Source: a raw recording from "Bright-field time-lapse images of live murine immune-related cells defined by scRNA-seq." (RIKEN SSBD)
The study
The depositors filmed single live mouse cells in bright field (Nikon Ti2-E, 20x objective), then isolated each with an automated cell picker and assigned its type by single-cell RNA sequencing. One set covers three cell lines (T cell, leukemia, hematopoietic progenitor); the other covers primary peripheral blood mononuclear cells (CD4+ T, CD8+ T and B cells).

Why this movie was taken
It is one of many recordings in a collection pairing live images with sequencing-defined types, not chosen for any event. It shows one primary mouse CD4+ T cell; any other cell in view is of unknown type. No treatment or control is recorded; medium, temperature and substrate are unknown. Greyscale transmitted light, one focal plane, no reporter: brightness is optical contrast and depends on focus. 30 frames, 1 min apart, 0 to 29 min. The field is a 32 x 32 µm crop, enlarged 4x from 100 x 100 pixels (0.08 µm per pixel as shown), with fixed contrast and no frames averaged or dropped. The crop appears re-centred on the cell (inferred), so travel across the dish cannot be read.

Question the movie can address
What do the outline, size and internal contrast of this cell look like over 29 minutes, and do they change?

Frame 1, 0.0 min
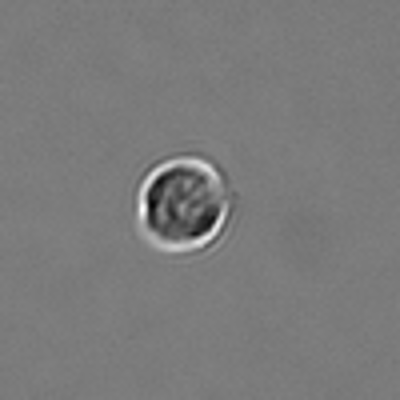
This is a single primary CD4+ T cell from mouse blood, a lymphocyte that helps direct other immune cells once its T cell receptor recognises peptide on MHC class II. Resting cells of this type are small: a nucleus packed with condensed chromatin fills most of the volume, leaving a thin shell of cytoplasm with a few mitochondria, under a membrane held in shape by cortical actin and myosin. When such cells polarise to crawl, they push out an actin-rich front and trail a uropod. Activated cells enlarge over many hours, so half an hour without a recorded stimulus tests mainly shape stability, cortical activity and integrity.

The cell is now rounded and unpolarised, about 7.5 µm across to the outer edge of its rim, which fits a resting lymphocyte, though size alone cannot prove quiescence. Its smooth, nearly complete refractile rim suggests an intact membrane under even cortical tension, with no lamellipodium, uropod or large bleb. The mottled interior probably combines chromatin clumps and organelles, which bright field cannot separate. On one flank the rim fades, beside a faint speck just outside; this could be a small protrusion, a local change in cortex or curvature, or simply focus. Whether it persists or grows will help decide. No other cell is in contact.

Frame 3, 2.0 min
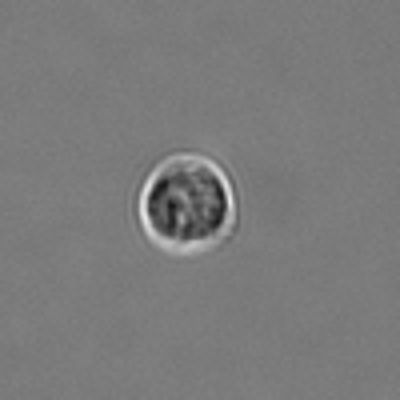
The T cell keeps its rounded, unpolarised form, but its contents and surface look different from minute to minute. The pattern of chromatin and organelles is rearranged at 1 min and again at 2 min, with no patch I can follow across. A loosely attached cell rolling or tilting would bring new parts of the nucleus and cytoplasm into focus; nuclear rotation, organelle transport or a focus shift could contribute. True chromatin reorganisation on this scale within a minute is less likely.

The weak stretch of rim closes by 1 min and the speck beside it is gone, which argues against a growing protrusion there. By 2 min the cell is slightly longer along one axis, with a broader, softer border at one end and the adjoining flank. That could be cytoplasm gathering beside an off-centre nucleus, a mild cortical bulge, or part of the cell out of focus. Without persistence it is not evidence of polarisation or swelling, and the continuous border still fits an intact membrane.

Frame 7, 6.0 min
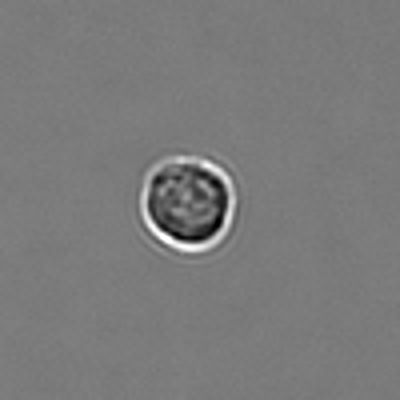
The T cell is restless at its edge for several minutes, then returns to a compact, round form. The broad, soft margin noted at 2 min is still there at 5 min, so it was more than a one-frame flicker. At 3 min, layered pale crescents separate the dark central body, probably mostly nucleus, from the outer border on opposite flanks. The cell is then oblong at 4 min and flatter-sided at 5 min.

Thin cytoplasm or shallow membrane folds, shifted by uneven actomyosin tension, could produce this. A loosely held cell tilting through focus could mimic much of it. Neither the outline nor the margin settles into a front and rear, so there is no sign of crawling polarity.

By 6 min the border is narrow and sharp again, and the interior darker at its edge. This could reflect cortical rounding, but the stronger contrast may partly be focus. The reversal, with little net size change, argues against sustained swelling or spreading.

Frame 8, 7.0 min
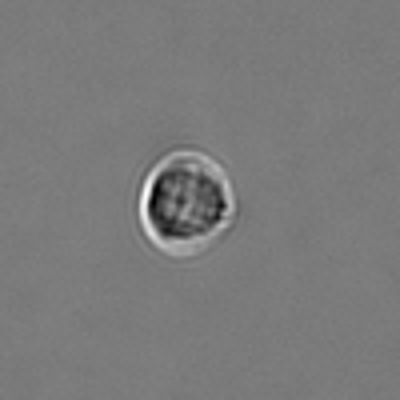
The T cell's compact form at 6 min was brief: within a minute its edge is uneven again, with the outline about 1 µm longer along one axis but hardly changed across it. A pale, smooth cap now separates the dark central body from the border at one end, and a thinner layered one does so near the opposite end, much like the crescents at 3 min. Their return suggests repeated edge fluctuation rather than steady growth.

The caps may be organelle-poor cytoplasm filling shallow bulges where the cortex yields to internal pressure, or thin actin-rich folds. Tilting of an off-centre nucleus could also expose them. One flank stays sharply bordered, so a uniform focus shift alone is unlikely.

On the other flank the border forms a small corner, with dark contents close to it; this may be a fold or the meeting point of two bulges. With margins at both ends, the cell still shows no clear front and rear.

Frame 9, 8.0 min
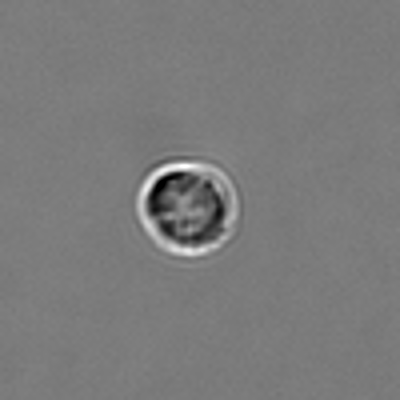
The T cell rounds up again within a minute. It draws in about 1 µm along the axis that was long at 7 min and widens slightly across it, so its projected area barely changes. That fits a fixed volume being redistributed under a contractile cortex rather than swelling or shrinkage. A slightly oblong cell turning on the dish would look much the same.

Both end caps are gone and the border there is narrow and bright, while a thin layered crescent now lies along one flank, partly where the upper cap had reached. A cytoplasmic bulge or membrane fold may have shifted around the cell, or a tilt may have brought the nucleus closer to the opposite side. The small corner has smoothed out, so it was not a growing protrusion.

The contents are now darkest at their edge and paler centrally, as at 6 min, perhaps partly because of focus. Rounding has now recurred without a lasting front or rear, which favours reversible fluctuation over crawling polarity.

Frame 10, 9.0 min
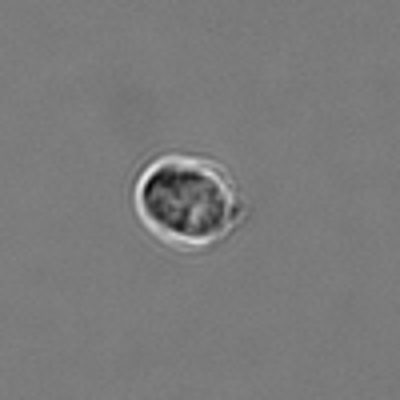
The T cell loses its round form again within a minute and, for the first time since the start, has a distinct small projection. The dark body becomes oval, narrowing by several tenths of a micrometre across its short axis. At one end a faint border peaks about 1 µm beyond the main rim and encloses a dark speck. The thin layers along the adjoining flank, where the crescent lay at 8 min, now sit outside a bright inner line and run toward this point.

A thin fold or bulge of cytoplasm, perhaps holding a small organelle, would explain this, with the inner line probably marking the edge of the nucleus-filled body. Cortical contraction could push cytoplasm there, or local actin could extend it; a tilted cell or an attached particle remains possible.

The projection resembles the weak rim and speck at 0 min, so that feature may also have been a brief protrusion. One end now differs from the other, but only persistence would make this a uropod or a leading edge.

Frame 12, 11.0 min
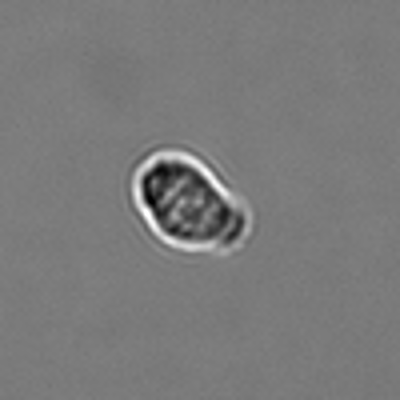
The T cell changes from round to its most asymmetric shape so far within a minute, and cortical actomyosin squeezing cytoplasm toward one end is a likely cause. At 10 min it is nearly round, about 8 µm across, with a broad pale margin on one side and a small ragged point where the rim breaks. By 11 min it is roughly 10 µm long and 7 µm wide, with a projected area about a fifth larger. A sphere drawn out this far at constant volume would gain about 15% in silhouette, so reshaping explains most of the increase without swelling. A tilting elongated cell is a weaker explanation, because its end-on view should be about as narrow as its width.

A blunt cap with dark contents now sits at one end, separated by a pale line and a slight waist from the probably nucleus-filled body. It could be an early uropod, where crawling T cells gather organelles, or a bleb or broad fold. Against the camera's fixed background the body shifts about 2 µm toward the cap, whereas a uropod should trail; but it was already drifting that way while round, so the shift may be passive. The projections at 9 and 10 min sat at different places on the outline, so either the protrusion is mobile or the cell turned. Polarisation is now plausible, but unproven without persistence.

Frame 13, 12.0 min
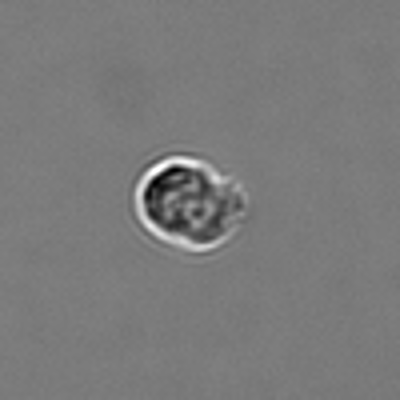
The T cell partly rounds up but keeps a protrusion on roughly the same side, now probably a thin, ruffling sheet rather than a compact cap. Its long axis shortens from about 10 to 9 µm while the body widens slightly, which again fits redistribution of a fixed volume by cortical tension. The smooth, dark-filled cap of 11 min is replaced by a faint, ragged, grainy extension where the bright rim is interrupted. A bleb usually has a smooth, round border, so this texture favours actin-driven folds of thin cytoplasm and weakens my uropod reading. A bleb being drawn back in, or the cap seen after a turn, remains possible.

A notch beside the protrusion and a shallow dent on the lower flank suggest uneven cortical contraction. The rest of the rim stays bright and the contents retain contrast, so the gap need not mean rupture. One-sided activity has now lasted two frames, hinting at polarity without establishing crawling.

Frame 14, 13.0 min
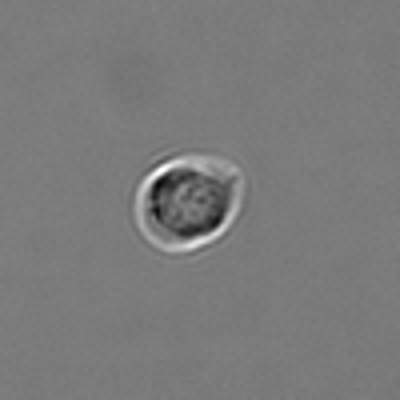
The T cell replaces its ragged extension with a smooth one within a minute, so its surface activity continues without settling into a stable protrusion. The grainy sheet of 12 min is gone, and the notch beside it is now covered by a pale, smooth-edged cap that tapers to a corner. This fits thin cytoplasm flowing into a neighbouring bulge, or a membrane fold being drawn in as another spreads. A cell turning so that the same fold is seen at another angle could look similar.

A short dark strand links the probably nucleus-filled body to the corner; it may be cytoplasm with organelles, or the fold's edge. A thinner pale margin on the opposite side recalls the paired margins at 7 min and weakens the case for a single front.

The border is continuous again and overall size is nearly unchanged, further evidence against rupture at 12 min. Activity stays on roughly the same side for a third frame, but its changing form leaves crawling polarity unproven.

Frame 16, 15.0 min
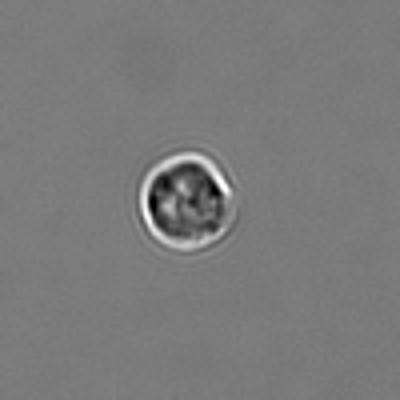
The T cell gives up its one-sided protrusion and returns to a compact form, so the hint of polarity from 11 to 13 min was probably transient. By 14 min the pale corner cap is gone, while a layered margin and a tiny ragged point appear at the lower end. By 15 min those have gone too, and the cell is nearly round, just under 8 µm across. Cortical contraction may have drawn one fold in while another pushed out, but a cell turning could carry the same fold to a new position or out of the plane. The slightly smaller projected area therefore need not mean volume loss.

One flank is now straight, and its bright rim fades below a small corner. A faint border still encloses the contents there, which suggests a thin fold or local curvature rather than rupture, much as at 0 min. The coarser light and dark patches inside may be chromatin and organelles seen at a new angle or focus.

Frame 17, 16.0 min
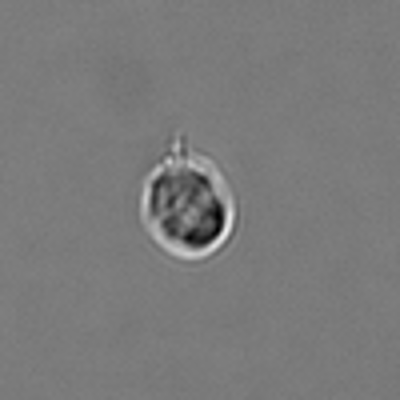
The T cell now bears its narrowest projection so far, a spike reaching roughly 2 µm beyond the body, while the rest stays compact and slightly elongated. In other cells actin bundles can extend a filopodium this far within a minute, so growth since 15 min is plausible. It could equally be a membrane tether or retraction fibre left at an attachment point, or the edge-on view of a thin fold, and a cell turning may simply have brought it into view. Against the camera's fixed background the body shifts a little over 2 µm since 15 min, mostly sideways and slightly toward the spike rather than away from it, which gives little support to a fibre pulled out behind.

The main rim is interrupted at the spike's base, beside a small bright speck, whereas the weak flank of 15 min is bordered again. That closure supports a local fold or curvature there rather than rupture. Pale margins lie along two roughly opposite flanks, and the darkest contents crowd the side away from the spike, perhaps an off-centre nucleus. The spike alone does not make that side a front or uropod.

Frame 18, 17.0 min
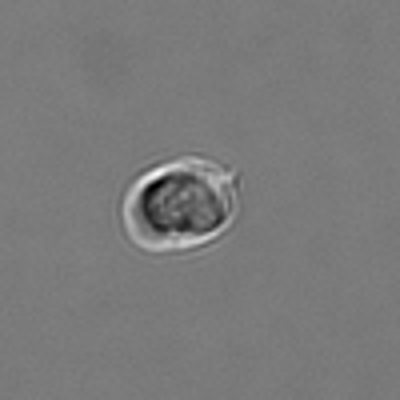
The T cell elongates and replaces its spike with a broader, layered fold at a different place on its outline. The cell goes from about 8.7 by 7.5 µm to roughly 9.4 by 7.3 µm with little change in projected area, which again fits reshaping rather than swelling.

The narrow spike is gone; a short, ragged corner now tops thin pale layers that wrap one end, probably folded membrane and cytoplasm. The spike may have been this fold seen edge-on, which weakens the filopodium reading, but retraction of one structure and growth of another would look the same. Simple in-plane turning is not enough, because the darkest contents do not move round by the same angle.

A smooth, pale cap sits at the opposite end, probably organelle-poor cytoplasm beside the nucleus. The dark body is notched on one flank, perhaps an indented nucleus or a gap between organelles. The two ends differ, as they did at 11 min, but polarity still needs persistence.

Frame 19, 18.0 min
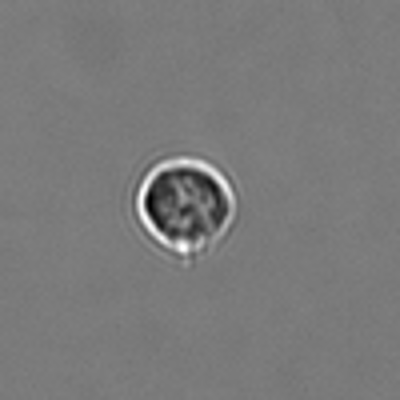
The T cell draws back into a compact, nearly round form within a minute, so the difference between its ends at 17 min did not become stable polarity. Its long axis shortens from about 9.4 to 8 µm while its width grows slightly, consistent with cortical actomyosin pulling in both the smooth cap and the layered fold. The projected area is roughly a tenth smaller, but thin cytoplasm may simply lie above or below the focal plane, so this is not evidence of volume loss.

A stub about 1 µm long now projects from a different side, with a bright bead at its base and a faint stretch of rim beside it. Similar combinations of weak rim, speck and point appeared at 0 and 16 min, which suggests that one small fold or membrane tether may persist as the cell turns. Repeated formation of new protrusions remains possible. The faint flank still has a border, and the contents keep their contrast, giving no clear sign of rupture.

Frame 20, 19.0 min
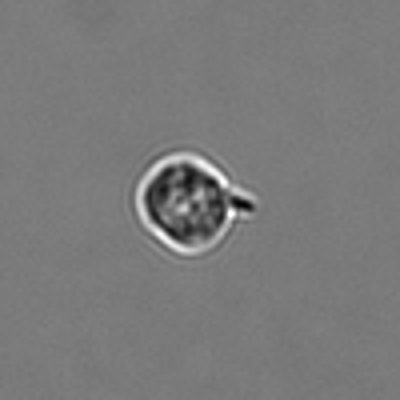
The T cell now carries its most substantial narrow projection, a short stalk about 2 µm long, while the rest stays compact at roughly 8 µm across. Its dark core and bright edges resemble the cell body, so it is probably a cytoplasm-filled stalk or a membrane fold seen edge-on. That makes the thin tether suggested at 18 min less likely if this is the same structure.

The stub of 18 min is gone and the faint rim there is bordered again. The stalk stands about a quarter-turn round the outline and again has a bright bead at its base, which favours one persistent protrusion carried into focus as the cell turns. Retraction of one and rapid growth of another remains possible, as does an attached particle, although the rim opens at the base as if membrane and cytoplasm continue into the stalk.

The adjoining flank is straighter, which may reflect cortical tension. A small uropod is plausible, but no matching front is visible, and the body's shift of about 3 µm against the camera's fixed background runs nearly at right angles to the stalk. That movement does not mark the stalk as a rear, so crawling polarity remains unproven.

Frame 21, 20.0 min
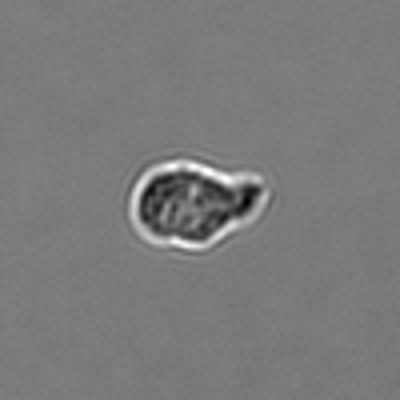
The T cell is now drawn into a hand-mirror shape, its longest form so far, probably because cortical actomyosin is narrowing the body and pushing cytoplasm into the stalk. From tip to opposite end it reaches about 11 µm, up from 10 µm with the stalk at 19 min, while the body narrows from about 8 to 7 µm. Projected area rises by nearly a fifth. Stretching at constant volume also enlarges a silhouette, and some flattening is possible, so the larger outline need not mean swelling.

The projection stays on the same side but broadens into a dark-filled cap, and the body tapers into it with a nearly continuous border. This makes an attached particle or thin tether unlikely. A fold turning from edge-on to face-on could explain the wider cap, but less easily the narrower body.

A cap joined by a neck resembles the uropod of polarised T cells and revives the reading from 11 min. However, the body shifts about 4 µm against the camera's fixed background, more toward the cap than away from it, whereas a uropod should trail; passive drift could explain the shift. The opposite end is smoothly rounded without a visible lamellipodium, so crawling remains unproven. A small notch in the lower flank may mark uneven contraction.

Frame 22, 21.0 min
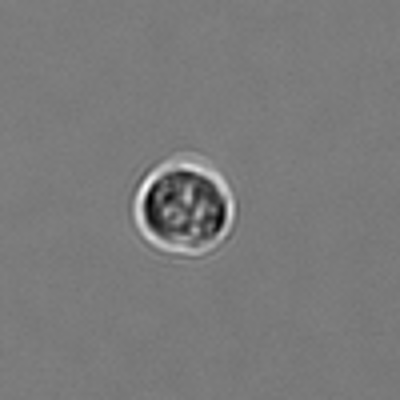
The T cell loses its hand-mirror shape and rounds up within a minute, probably as cortical tension draws the stalk and cap back into the body. Its length falls from about 11 to 8 µm while the body widens by roughly half a micrometre. The smaller projected area fits a stretched cell becoming thicker and rounder, so it need not mean volume loss.

A cell turning end-on would also hide the stalk, but a pale streak in the upper interior and a shallow dent in the lower border keep similar places. If these are the same features, retraction is more likely than a large turn. The uropod-like shape of 20 min therefore looks transient, and stable polarity less likely.

A faint, smooth layer now rises less than 1 µm above the upper rim, perhaps a thin membrane fold or small bleb partly out of focus. The bright border and well-contrasted contents give no sign of rupture.

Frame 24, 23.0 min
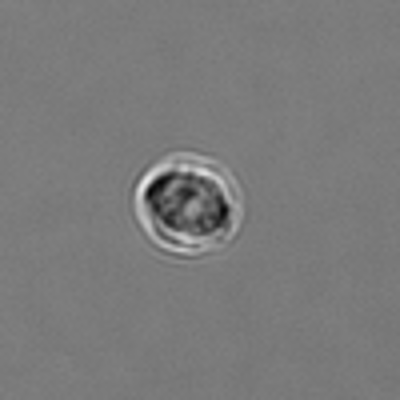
The T cell stays compact but regains a layered edge, probably because thin cytoplasm or membrane folds spread around its denser, nucleus-filled body. The faint layer seen above the rim at 21 min thickens into a pale cap by 22 min, while the opposite border becomes broad and grainy. By 23 min the upper layer runs down the adjoining flank and a dark-lined crescent lies along the lower side. Persistence over three frames and sideways extension favour a fold over the small bleb I also suggested at 21 min.

The dark body narrows by about 0.7 µm across its short axis and becomes oval, while the outer outline, layers included, lengthens from about 8 to nearly 9 µm and hardly changes across. Uneven cortical tension could redistribute cytoplasm this way; an oval nucleus turning, with some focus change, could look similar. The cell may be flattening slightly, but the crescents at 3 min were brief too. With layers on opposite sides, and no stalk regrown, the cell shows no clear front or rear.

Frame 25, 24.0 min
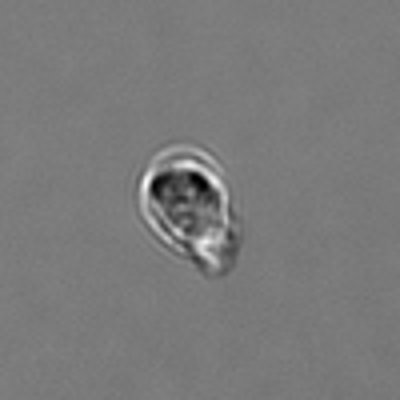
The T cell breaks from its compact form within a minute and becomes front-to-rear asymmetric again, probably as uneven actomyosin tension narrows the body and drives cytoplasm out at one end. Its length rises from roughly 8.5 to 11 µm while the body narrows to about 7 µm, so reshaping explains it better than swelling.

A broad, ragged protrusion about 2 to 3 µm long now extends from the side where the margin was already irregular at 23 min. Its uneven edge and bright internal streak suggest ruffled or folded membrane more than a smooth bleb. The body tapers into it, and the darkest contents, perhaps nuclear, crowd the far end. Opposite, the smooth layer has deepened into a distinct cap; the lower crescent also persists, so these folds outlast the brief crescents at 3 min.

Either end could be the front: the protrusion may be a uropod or a ruffling leading edge. Similar shapes at 11 and 20 min reverted, so polarity still needs persistence.

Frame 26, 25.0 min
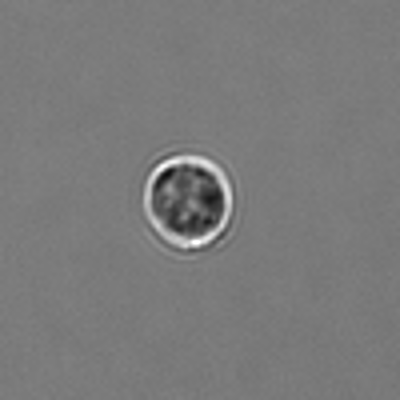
The T cell pulls in both the ragged protrusion and its surface folds within a minute, becoming one of its smoothest, roundest forms so far. Its length falls from about 11 to 7.5 µm while its width stays near 7 µm. Cortical actomyosin probably draws thin, spread-out membrane and cytoplasm back around the nucleus-filled body, so the smaller projected area need not mean volume loss.

An elongated cell turned end-on would also look about 7 µm wide and round, so its size cannot exclude turning. However, the crescent along the lower flank has gone along with the end cap and protrusion, which favours retraction. A bright bead on the rim near the protrusion's former base may be a remnant fold.

This third reversal, after 11 and 20 min, argues against stable polarity, and the slight flattening I suggested at 23 min has not lasted. The cell is again close to its starting size, with a continuous border and well-contrasted contents, giving no sign of growth or rupture.

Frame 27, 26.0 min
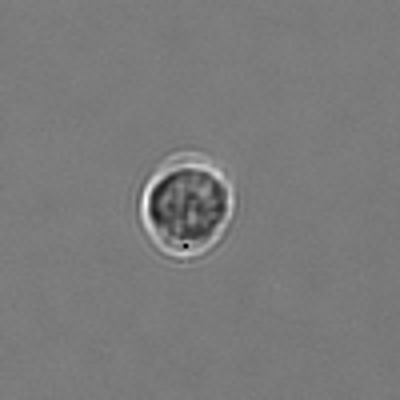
The T cell loosens from its smooth, round form within a minute, regaining thin margins at opposite ends around a compact body. A faint, smooth-edged layer rises a little under 1 µm above the upper rim, much as at 21 min. At the lower end, a pale cap separates the dark contents from a slightly tapered border. Total length grows from about 7.5 to 8.5 µm, but the probably nucleus-filled body hardly changes size, so spreading cytoplasm or membrane explains this better than swelling.

Local relaxation of the cortex could let shallow bulges form, or actin could extend thin folds. Tilting of an off-centre nucleus could expose the lower cap, and the folds that seemed retracted at 25 min may partly have been out of focus.

The black dot in the lower cap is about one camera pixel and unusually sharp, so it may be a pixel artefact rather than an organelle. With margins at both ends and a continuous border, the cell shows neither clear polarity nor rupture.

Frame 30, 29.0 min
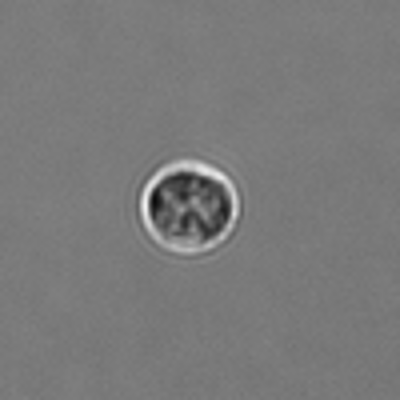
The T cell draws its thin end margins back in by 27 min and then stays compact, its longest run of smooth, round outlines in the movie. Its length falls from about 8.5 to 7.5 µm while its width stays near 7.5 to 8 µm, as expected if cortical tension gathers cytoplasm and folds around the nucleus; folds lying out of focus could add to the effect. A faint speck outside the rim at 28 min is gone a minute later, so it is not a growing protrusion.

The contents still rearrange, though a dark arch seems to keep its place from 28 to 29 min, hinting at less turning. Yet the round cell shifts about 5 µm against the camera's fixed background in that minute, its largest step in the movie, so it seems to have been carried along without rolling. By 29 min one flank is flatter and the margins at opposite ends broaden slightly, so cortical activity has probably not stopped. The sharp black dot, one camera pixel in one frame only, is probably a brief detector or recording fault.

Over 29 minutes the cell shows repeated, reversible shape changes without lasting polarity, clear growth or signs of rupture. This fits a living, unspread lymphocyte, but does not establish its activation state.

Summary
This CD4+ T cell behaves as a small, unspread lymphocyte: a nucleus probably fills most of it, thin cytoplasm surrounds that, and cortical actomyosin probably sets the outline. Tension gathers membrane and cytoplasm into a round form; local relaxation or actin growth would let folds and bulges out.

The cell starts round, about 7.5 µm across, forms transient pale margins (3 to 8 min) and shows a small projection at 9 min. It elongates three times, to about 10 µm at 11 min and 11 µm at 20 and 24 min. The first episode subsides by 14 to 15 min; the other two reverse within a minute. A narrow spike at 16 min and a stalk at 19 min come between, the stalk broadening into the hand-mirror shape at 20 min. The silhouette grows by nearly a fifth within the minute at both 11 and 20 min and shrinks again on rounding. Stretching at constant volume can explain most of this, with some flattening possible. From 27 to 29 min the cell stays compact, ending near 7.5 to 8 µm. Turning of a loosely held cell probably contributes to some changes, but less easily explains body narrowing during elongation.

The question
Largely answered for outline and size, less so for the contents. The outline clearly changes: it is round at 0, 21 and 29 min, oval with a projection at 9 min, spiked at 16 min and elongated at 11, 20 and 24 min. Every departure reverses, so no lasting polarity appears. Size shows no trend: measured to the same edge, the cell averages about 7.5 µm across at both start and end, though volume cannot be read from one plane. Internal contrast stays strong, but its pattern is usually no more alike between consecutive frames than between distant ones. The movie cannot separate chromatin or organelle movement from turning or focus, nor show activation state.

Travel can be read after all, against the camera's fixed background: the cell moves about 38 µm net, roughly 2 µm per minute, mostly along one diagonal. Its cause is uncertain. It moves while round as well as elongated, and a B cell in another recording moved about 60 µm while staying round before coming to rest. Passive drift is therefore possible, and slow stage movement cannot be excluded in this plate.

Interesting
1. The cell elongates and rounds up repeatedly, at 11, 20 and 24 min. This could be abortive polarisation without a sustained cue. Lack of adhesion alone is a weaker explanation, since naive human CD4+ T cells polarise in soluble CCL21 on a non-adhesive surface (PMC10562802). Other CD4+ cells in this collection reach longer, front-and-tail shapes and also round up, and a B cell elongates too, so this is not special to this cell. I am confident of the shape changes, but only moderately of contractility as their cause. Migrating mouse CD8+ T cells cycle in shape about every 100 s (PMC9090490), so frames a minute apart may miss steps. Faster three-dimensional imaging with an F-actin reporter, with and without chemokine or a myosin inhibitor, would test it.

2. A weak rim, speck or projection recurs at different places (0, 9, 16, 18 and 19 min). One persistent fold or uropod-like structure may be carried round as the cell turns, or new ones may form. The large protrusions at 11, 20 and 24 min all lie on the side toward which the cell is drifting, which does not fit a trailing uropod if the cell is propelling itself, but means little if it is carried. My confidence in a single structure is low. A membrane dye with uropod and nuclear markers, filmed every few seconds beside inert beads to measure flow, would distinguish these.

3. A dark arch seems to persist from 28 to 29 min, although the round cell shifts about 5 µm in that minute. Rolling over that distance should have replaced the pattern, so the cell may have slid or been carried, or the stage may have moved. Turning and travel may thus be separate; confidence is low, from two frames. Tracking labelled chromatin and mitochondria in loose and gently immobilised cells, with fixed marks on the dish, would test this.

